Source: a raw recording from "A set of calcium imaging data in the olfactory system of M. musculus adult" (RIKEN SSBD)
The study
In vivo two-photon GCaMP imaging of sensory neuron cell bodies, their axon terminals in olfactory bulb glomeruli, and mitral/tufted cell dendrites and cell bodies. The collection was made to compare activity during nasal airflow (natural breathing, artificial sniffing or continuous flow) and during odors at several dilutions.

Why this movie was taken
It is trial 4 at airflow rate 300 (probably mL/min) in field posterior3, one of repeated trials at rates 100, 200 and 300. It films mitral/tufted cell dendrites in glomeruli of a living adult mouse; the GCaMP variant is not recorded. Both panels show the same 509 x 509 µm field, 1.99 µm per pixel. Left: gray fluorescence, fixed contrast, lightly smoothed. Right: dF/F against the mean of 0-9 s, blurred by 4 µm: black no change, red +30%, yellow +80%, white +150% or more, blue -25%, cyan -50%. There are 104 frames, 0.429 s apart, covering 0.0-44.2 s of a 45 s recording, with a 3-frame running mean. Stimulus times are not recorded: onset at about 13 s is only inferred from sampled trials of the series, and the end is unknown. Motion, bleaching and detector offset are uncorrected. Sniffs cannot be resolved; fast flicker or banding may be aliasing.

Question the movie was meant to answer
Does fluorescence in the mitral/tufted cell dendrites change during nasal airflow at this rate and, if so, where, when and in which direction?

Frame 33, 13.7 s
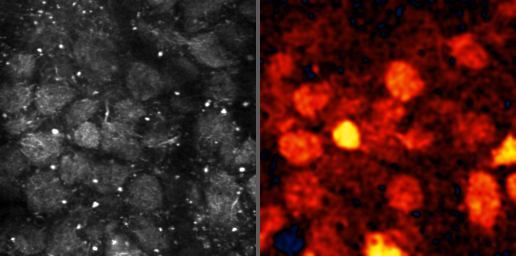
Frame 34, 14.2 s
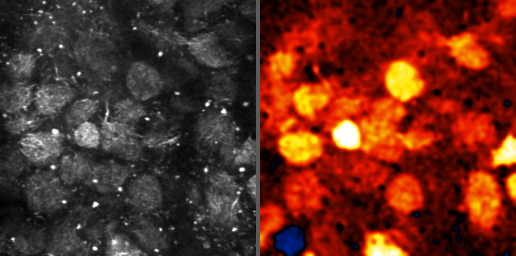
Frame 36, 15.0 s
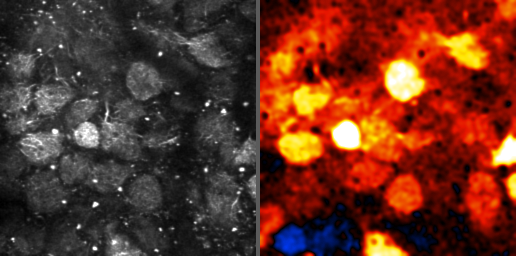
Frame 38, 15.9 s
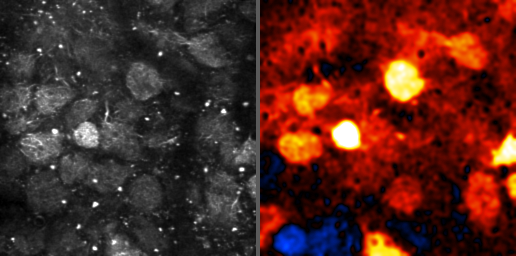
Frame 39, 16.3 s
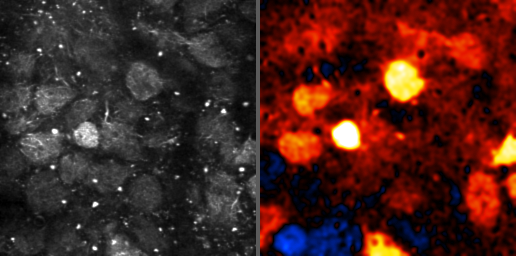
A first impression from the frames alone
Deep suppression during airflow is followed by overshoot and stronger pulsing. Seen: the tuft pulses by 9-14% before airflow, falls to about 22% below its mean while nearly everything else brightens, overshoots from about 27.3 s, and pulses to 34% at 32.2 s and nearly 30% at 37.8 s. The notes say the suppression and rebound recur in companion trials. Established: short-axon cells can inhibit external tufted cells and boost rebound through dopamine. Inference: airflow may silence ongoing bursts and leave the bursting stronger for more than 10 s, a form of short-term memory within one glomerulus. Reduced sensory input followed by recovery is the alternative.

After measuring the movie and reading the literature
Airflow silences one glomerulus, which then overshoots
In six of six trials of one field, air through a mouse's nose dimmed and stilled one spontaneously pulsing glomerulus, which then became brighter than before for several seconds; clearly stronger pulsing afterwards was not established, and the cause was not tested.

Two decisive tests could not be run: there is no zero-flow trial, and sensory terminals were not imaged. What follows describes one glomerulus in one field over six trials.

The corner glomerulus is a sharply bounded unit whose two halves pulse together. During flow it dims by 27-35% and its pulsing nearly stops in six of six trials. Its level during flow varies by 2.0% across trials against 5.2% in baseline, which fits activity being shut off; but an upper neighbour is equally constant, and the lowest-flow trial has a slightly higher floor, so a fixed floor is suggestive only. Running averages, motion and saturation do not explain the dip. Fall onset relative to airflow is unresolved: one trial starts falling before 12 s.

Afterwards the mean is raised by 12-27% over 28-36 s, in six of six. The later rise, 7-14%, is also positive in six of six but overlaps differences between the two halves of baseline (-7 to +8%), and two trials dip below baseline.

Stronger pulsing is not established. Absolute pulse SD is 1.3-fold higher on average, but halves of the baseline alone differ by 0.50-1.77, late ratios average about 1, and only two of six trials stay raised late. Relative to the raised level, pulses are smaller in six of six. The main movie's large late pulses are a favourable example.

The mechanism is untested. Rebound has support: another suppressed glomerulus, at the left edge, also overshoots in six of six, and the corner unit is above 94% or more of the other tiles. It also has counter-evidence: outside the corner unit, suppressed tiles overshoot no more often than others (18 of 68 against 378 of 1432), glomeruli with little suppression rise, and the right neighbour fails to rebound over 28-36 s in five of six. A shared after-effect of airflow is at least as likely; reduced sensory drive could equally cause the dip.

The nearest paper opened reports clean-air suppression of superficial tufted cells in vivo; rebound in external tufted cells is known from slices. What remains is a sustained, whole-glomerulus dip and raised level after plain airflow, which I did not find in the passages read. The presumed source was inaccessible and may plot it. Short-term memory is not shown. Zero-flow trials of equal length, paired terminal imaging and receptor block would decide.

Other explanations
Not exclusive; suppression and overshoot may have different causes.
1. Rebound of external tufted cells boosted by short-axon-cell GABA/dopamine as main cause of the overshoot: 20%. For: slice work as cited; corner unit and G both dip then overshoot, 6 of 6. Against: no enrichment among suppressed tiles (18/68 against 378/1432), right neighbour fails to rebound in 5 of 6. Needed test, receptor block, not possible here.
2. Reduced then recovering sensory input as cause of the suppression: 35%. For: resting glomerular activity depends partly on sensory neurons and airflow. Needed test, terminal imaging in this glomerulus, not available.
3. Field-wide after-effect of airflow contributing to the overshoot: 45%. For: 14-42% of tiles exceed +8%. Against: median tile only +0.3 to +6.4%, upper neighbour and I not raised.
4. Spontaneous drift: under 5% for the early overshoot, about 20% for the late one. Baseline halves differ by -7% to +8%, overlapping the late +6.8 to +14.4%, though the late sign is positive in 6 of 6.
5. Sampling of few irregular pulses explains 'stronger pulsing': 60% (split-half SD 0.50-1.77).
6. Motion, focus, bleaching: under 5%. Within-trial shift under about 1 px; half-ROI coherence 0.94-0.98. Bright spots are mixed: -4.1 and -4.9% after flow in main, +5.6% and +4.0% during flow in 300_1 and 100_1, +1.8% at most after flow; smaller than the overshoot.

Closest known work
Nearest opened: PMC6597857. Phasic suppression by inhaled clean air in 21 of 231 superficial tufted and 2 of 89 mitral cells in vivo, with detection depending on baseline activity. Same: clean air suppresses active tufted cells. Left as new: sustained suppression of a whole glomerulus over about 10 s, then a raised mean level; no overshoot in the passages read.
PMC7304284 (opened): cites Liu 2013 for inhibition then dopamine-boosted rebound in external tufted cells. Differs: slices, no airflow. Liu 2013 (PMC3727441) not in the open collection.
PMC11908152 (opened): odour excitation and suppression of mitral/tufted glomeruli grow together. Differs: odour, awake; no rebound in passages read.
PMC13116878 (opened): glomerulus-specific basal activity depends on sensory neurons and airflow. Differs: no suppress-then-overshoot passage found.
PMC3027679 (opened): deodorised airflow in rat, suppressive and null unit patterns. Differs: electrophysiology; no post-flow overshoot found.
PMC6620393 (opened): rebound bursting of external tufted cells after hyperpolarising steps, slices.
PMC3610170 (opened): no equivalent found.
PMC4633092, PMC5039244: not in the open collection.

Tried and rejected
Raw-data processing: the 3-frame running mean smooths events and blurs onset, but the same averaging leaves SD only 0.0020-0.0031 during flow, so it does not create the pulses or the dip. Aliasing of breathing into slow pulses cannot be excluded at 0.43 s; intervals of 1.7-8.6 s are irregular. Display gamma, ROI and filter change sizes, not the suppression or mean overshoot. No pre-suppression excitation: mean at 12.3-13.4 s is 9.7, -14.4, 7.8, 6.5, -3.1 and 2.7% (p=0.70), but three trials have a pulse just before the fall and in 300_2 the fall starts before 12 s, so onset timing is unresolved. Scaling of pulse size with level: no correlation within windows (r=-0.02 and 0.13), so not shown. Time-locking of pulses across trials: mean r 0.19 before, 0.30 after, not tested for significance. Flow-rate dependence: one trial each at 100 and 200, not testable. All five extra movies used. My earlier statements that the level stays above baseline, that the floor is the same at all rates, and that rebound is neither necessary nor sufficient are withdrawn after a check.

